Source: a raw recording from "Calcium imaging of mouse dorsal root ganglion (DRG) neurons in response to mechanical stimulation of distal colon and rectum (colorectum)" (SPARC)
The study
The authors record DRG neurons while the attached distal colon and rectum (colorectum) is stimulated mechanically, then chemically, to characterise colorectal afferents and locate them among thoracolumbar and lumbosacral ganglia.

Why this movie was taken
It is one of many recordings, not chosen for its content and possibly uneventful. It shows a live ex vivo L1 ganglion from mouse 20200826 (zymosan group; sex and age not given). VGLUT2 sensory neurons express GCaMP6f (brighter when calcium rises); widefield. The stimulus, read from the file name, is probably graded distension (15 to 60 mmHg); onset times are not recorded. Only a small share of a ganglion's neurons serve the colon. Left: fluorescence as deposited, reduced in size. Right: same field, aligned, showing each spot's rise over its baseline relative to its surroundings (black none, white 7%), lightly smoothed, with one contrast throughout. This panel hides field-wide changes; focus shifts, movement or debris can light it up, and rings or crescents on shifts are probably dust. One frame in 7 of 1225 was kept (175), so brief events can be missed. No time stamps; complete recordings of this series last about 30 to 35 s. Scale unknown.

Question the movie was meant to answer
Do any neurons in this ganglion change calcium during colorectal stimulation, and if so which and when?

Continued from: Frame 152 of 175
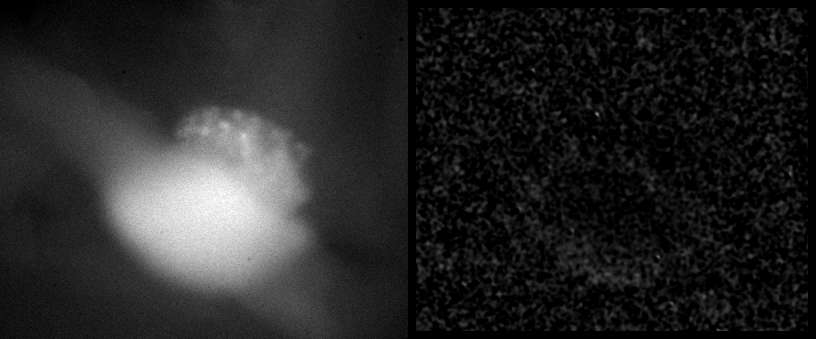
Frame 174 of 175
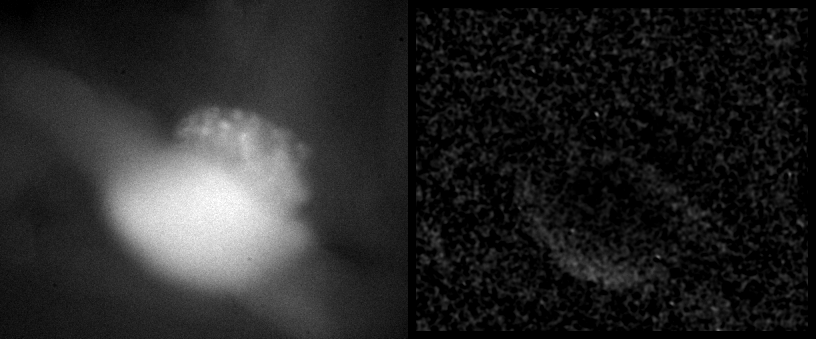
The ganglion holds still for these last four seconds or so, and no resolvable neuron fires distinctly. The flank somata keep one position and the mass stays within about 1% of constant brightness, with no fifth displacement. The haze inside the margin gathers slowly into a crescent by about frames 159 to 163 and persists through 174, and a fainter band follows the lower flank and its border with the mass. Gain on both sides without movement fits slow focus, tilt or light drift. Graded calcium entry into blurred neurons could develop this slowly, but would not be expected to trace the margins.

The flank somata end in their resting pattern, slightly softer than during the displaced periods. This recording therefore shows no convincing colorectal response. In mouse, ganglia from T10 to L1 are known to contain colorectal afferents, which travel in the lumbar splanchnic nerve, at lower density than in lumbosacral ganglia (PMC12401814). So the silence does not show that this ganglion lacks them: they may lie in the blurred mass, respond briefly or weakly, or not have been driven.

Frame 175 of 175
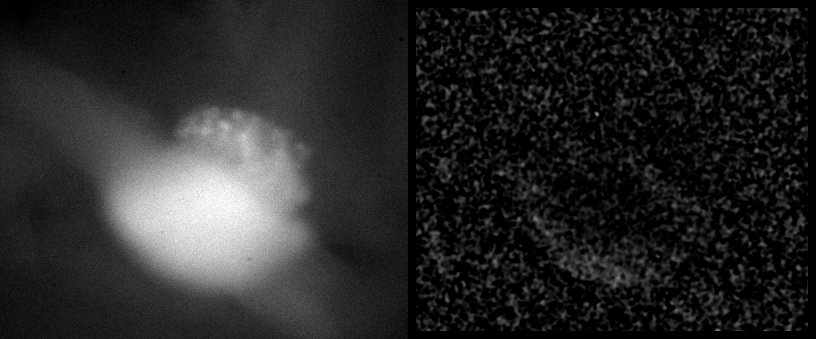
The ganglion ends the recording as it was about 0.2 s earlier, with no resolvable neuron firing. Its position and the brightness of the mass are unchanged, and the crescent inside its margin has the same average strength, though it looks more broken. The flicker is coarser across the whole field, including outside the tissue, probably because less averaging is possible at the last frame. The few brighter grains along the crescent therefore cannot be read as cells, nor the broken look as calcium being cleared.

The flank somata keep their resting pattern. The answer for this ganglion stays the same: no individual neuron can be identified as responding to colorectal stimulation, and the recurring changes along its borders are better explained by repeated movement and refocusing of the tissue, perhaps driven by distension itself. Brief or weak responses, and any among the blurred neurons, remain untested rather than excluded.

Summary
In this L1 ganglion, sensory-neuron somata link peripheral and central axon branches. Colonic stretch should make a few of them fire, and calcium entering with the spikes would brighten GCaMP6f. That sequence was never clearly seen. Assuming 30 to 35 s in total (about 0.2 s per kept frame), the resolvable flank somata held their resting pattern throughout.

The ganglion as a whole moved in four regular steps. It was displaced at frames 9 to 31, 41 to 64, 73 to 96 and 106 to 129, each for about 23 to 24 frames (close to five seconds), with returns of eight or nine frames between. In each, the flank somata shifted together toward the blurred mass and the mass lost focus and brightness. The flank shift was similar in the first two steps, then grew, reaching roughly a quarter of a soma width in the fourth. The inner crescent marks the returned state; the outer band marks the deeper displacements. The sharp dimming at frame 106 was the fourth onset and partly recoiled by frame 109. After the last return at frame 130, ganglion and bath brightened together at frames 143 to 145, and the ganglion then stayed still.

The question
This movie answers only partly. I saw no individual neuron that convincingly changed calcium, so I can name no responder and no response time. The evidence is clearest for about 37 soma-sized sites on the flank (compare frames 64, 96, 109 and 175): after correcting for movement, none rose reliably with the four steps. A test transient of about 5% lasting some 0.4 s would have been found in about nine of ten cases, one of 3% in about a quarter. In an L6 ganglion from the same dataset, stimulated by mucosal shear, neurons brightening by 3 to 7% stood out clearly. Responses in the blurred mass, and brief or weak ones, remain untested. Stimulus onsets are not recorded, but the four displacements give a probable timetable.

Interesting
1. The four equal displacements match four 5 s pressure steps described for a related preparation (PMC6513768), and a second recording of this ganglion shows the same timetable within one or two frames. Distension probably moves the ganglion mechanically (moderate to high confidence in a programmed cause, moderate in distension itself). The dimming is not strictly graded in the second recording, where the third step is deepest. Test by logging pressure with ganglion position, then repeating with the nerve slackened or calcium entry blocked: mechanical effects should survive blockade.

2. At frame 106 the mass lost a third of its brightness while tissue just outside it gained about 15%. Loss of focus or tilt explains this better than lamp failure or calcium clearance (moderate to high confidence), although some light was also lost from the whole field. Test with a calcium-insensitive red reporter.

3. A faint spot just inside the mass, near its border with the flank, rose over frames 54 to 58, peaked near 63 at about 1% or less, and faded by about 80. It outlasted the return at frame 65, unlike an edge artefact, but began nearly three seconds after the second step and did not recur in later steps, and rises and dips of similar statistical strength occur elsewhere. It could be one blurred neuron (low confidence). Test with every raw frame, focus on the mass, repeated distensions and retrograde labelling from the colon.

